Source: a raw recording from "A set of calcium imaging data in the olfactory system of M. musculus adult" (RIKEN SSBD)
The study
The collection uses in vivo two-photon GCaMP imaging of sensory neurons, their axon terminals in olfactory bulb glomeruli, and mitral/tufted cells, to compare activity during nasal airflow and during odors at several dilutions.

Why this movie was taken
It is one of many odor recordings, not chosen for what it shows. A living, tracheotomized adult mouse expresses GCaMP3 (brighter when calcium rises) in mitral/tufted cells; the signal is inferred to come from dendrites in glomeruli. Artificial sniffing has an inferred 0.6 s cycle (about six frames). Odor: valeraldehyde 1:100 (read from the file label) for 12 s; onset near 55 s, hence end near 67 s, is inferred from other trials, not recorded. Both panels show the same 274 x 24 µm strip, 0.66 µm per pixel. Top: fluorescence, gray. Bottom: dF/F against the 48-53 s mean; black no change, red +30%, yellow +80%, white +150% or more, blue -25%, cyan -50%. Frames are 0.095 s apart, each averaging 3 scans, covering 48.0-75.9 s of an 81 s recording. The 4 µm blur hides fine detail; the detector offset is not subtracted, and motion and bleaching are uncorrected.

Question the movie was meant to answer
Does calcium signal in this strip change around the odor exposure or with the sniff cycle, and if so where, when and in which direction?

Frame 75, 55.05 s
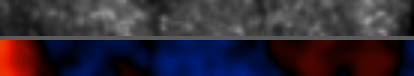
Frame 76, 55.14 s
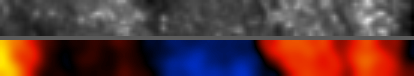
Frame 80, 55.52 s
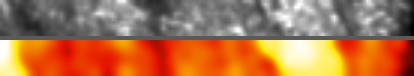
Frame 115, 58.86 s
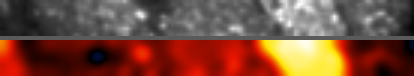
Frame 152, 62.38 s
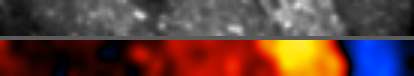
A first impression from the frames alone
A glomerulus switches from strong excitation to pulse-free suppression in mid-odor, while the adjacent one stays active. Seen: the neighbour's sniff peaks reach about 75%, weaken on each sniff from 57.14 s, cross baseline near 59.14 s, then settle 16-23% low with almost no pulse. The main core keeps pulsing above 100%. Its peaks come about 0.1 s before the main glomerulus while it still responds. From the notes: in three repeats this glomerulus stays excited until offset, so the switch depends on trial state. Inference: early peaks followed by collapse, including loss of the airflow pulse, would fit sensory neurons driven into conduction or depolarization block, with each burst cut short. Trial-variable lateral or local inhibition is the main rival.

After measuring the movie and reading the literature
One glomerulus falls silent while odor continues
In one of four recordings of the same odor in one mouse, a single smell-processing unit responded strongly for about three seconds and then fell silent while its neighbor kept responding; the cause was not tested, but a known candidate is sensory neurons driven too hard to keep signaling.

What cannot be tested comes first: these files hold no axon-terminal imaging, measured odor concentration, trial order or inhibition block, so the cause of this event is not shown.

What is seen is clear. In one of four opened trials with the same label, one glomerulus responds on every sniff, weakens from 57.1 s, falls below baseline near 59.1 s and stays there with almost no pulse until the odor ends near 67 s. Its bright neighbor keeps pulsing. In the other three trials it pulses until offset. At 62-66 s all its pixels are below baseline in _1 and none in any repeat.

Processing is an unlikely source. Three-scan averaging and a 4 µm blur act on a 0.1 s and few-micron scale and apply equally to the repeats; the excerpt has no repeated frames; texture persists through the fall. The detector offset and baseline choice affect percentages, not the collapse. Averaging does limit pulse-width and timing claims.

The low state resembles the silence that follows odor in all four trials, so _1 looks like an early entry into it. The reader's sensory-block idea predicted peaks that advance and narrow. They do not advance; narrowing is limited to two sniffs. After deconvolution, troughs reach the floor before peaks vanish. This fits shortened bursts, but also subtractive inhibition, and it overturns my earlier argument from proportional scaling.

A stronger effective dose in _1 is a reasonable inference: mid and absolute main responses fall, and late neighbor responses rise, in file order. Against it, the far-left glomerulus is not graded, main as dF/F is not highest in _1, and order is assumed. Baseline images differ slightly between trials (r 0.82-0.90 in this region).

The nearest known result, PMC11633753, shows mitral/tufted glomeruli and sensory terminals switching from sustained to below-baseline activity as concentration rises. It makes loss of sensory input the leading reading (about 55%; block itself about 35%), but its post-odor rebound is missing here for more than 8 s. Local or lateral inhibition stays at about 35%; PMC8059884 argues against it in general, PMC8474650 leaves room for it.

What remains possibly new is narrow: a switch at one nominal dose, in one of four trials, one glomerulus, one animal, followed sniff by sniff. The source paper was not found and may plot these trials. Imaging this glomerulus's sensory terminals over a fine concentration series would decide the cause.

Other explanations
1. Trial-variable lateral or local bulb inhibition (about 35%). For: the signal is postsynaptic; mid is more active in _1 (82% versus 19-64%); troughs are clipped first, as subtraction would give; no rebound. Against: main is similarly active in repeats without suppressing the neighbor (62-66 s: 135% in _1, 101-147% in repeats); PMC8059884 found suppressive mitral/tufted calcium responses nearly always accompanied by reduced glutamate.
2. Ordinary transduction adaptation without block (about 20%, inside the 55% for input loss). For: left and far-left also decline during odor. Against: the fall below baseline, which PMC11633753 argues is hard to get this way.
3. Different imaging plane in _1, or focus change (about 5%). Baseline texture in _1 correlates 0.82-0.90 with repeats in this region, so planes are close but not proven identical; _5 matches _1 best (0.90) though its response differs most. A different plane could not readily make the signal collapse mid-trial; texture persists through it.
4. Early odor end or sniff failure (under 3%). Main and mid pulse to about 67 s, left keeps its sniff pulse.
5. Bleaching or display scaling (under 2%). Both panels show the fall; repeats do not.

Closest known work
PMC11633753 (opened), the nearest: mitral/tufted glomeruli switch from sustained to rapidly adapting, below-baseline activity at high concentration with a smaller peak; also seen in nerve terminals, persisting with GABA-B/D2 blockers, and modeled as sensory-neuron block. Differs: ethyl tiglate and hexyl acetate, GCaMP6f, concentration changed on purpose, rebound after offset. Left as new here: a switch in one of four trials at one nominal dose, followed sniff by sniff, without rebound in the recorded time.
PMC8059884 (opened): inhalation-linked glutamate transients adapt strongly at higher concentration; suppressive calcium accompanies reduced glutamate. Differs: repeats averaged before analysis in the passages read.
PMC8474650 (opened): output declines across repeated presentations more than input, which favors a bulb contribution. Differs: not a mid-odor collapse.
PMC4585128 (opened): habituation after 30 s odor attributed to reduced peripheral input. Differs: tested after exposure.
PMC4672005 (opened): adaptation and concentration change mitral/tufted units similarly. Differs: single units, no collapse described in the passages read.

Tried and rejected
Focus or motion: not supported. Repeated frames and saturation: rejected. Advancing peaks: tested by phase fits and single-peak timing, not found. Lead over main as a precursor: rejected, similar in repeats. Narrowing: weak, two sniffs. Proportional scaling as evidence against subtraction: proposed by me, then withdrawn after deconvolution. Indicator decay: rejected, the fall is 2-3 times slower than at offset. Spreading wave: not supported; crossing times span 0.7 s, latest beside the bright main glomerulus, where signals mix. A mixture of switching and non-switching pixels: rejected, 100% below baseline. Trial _2: unavailable.

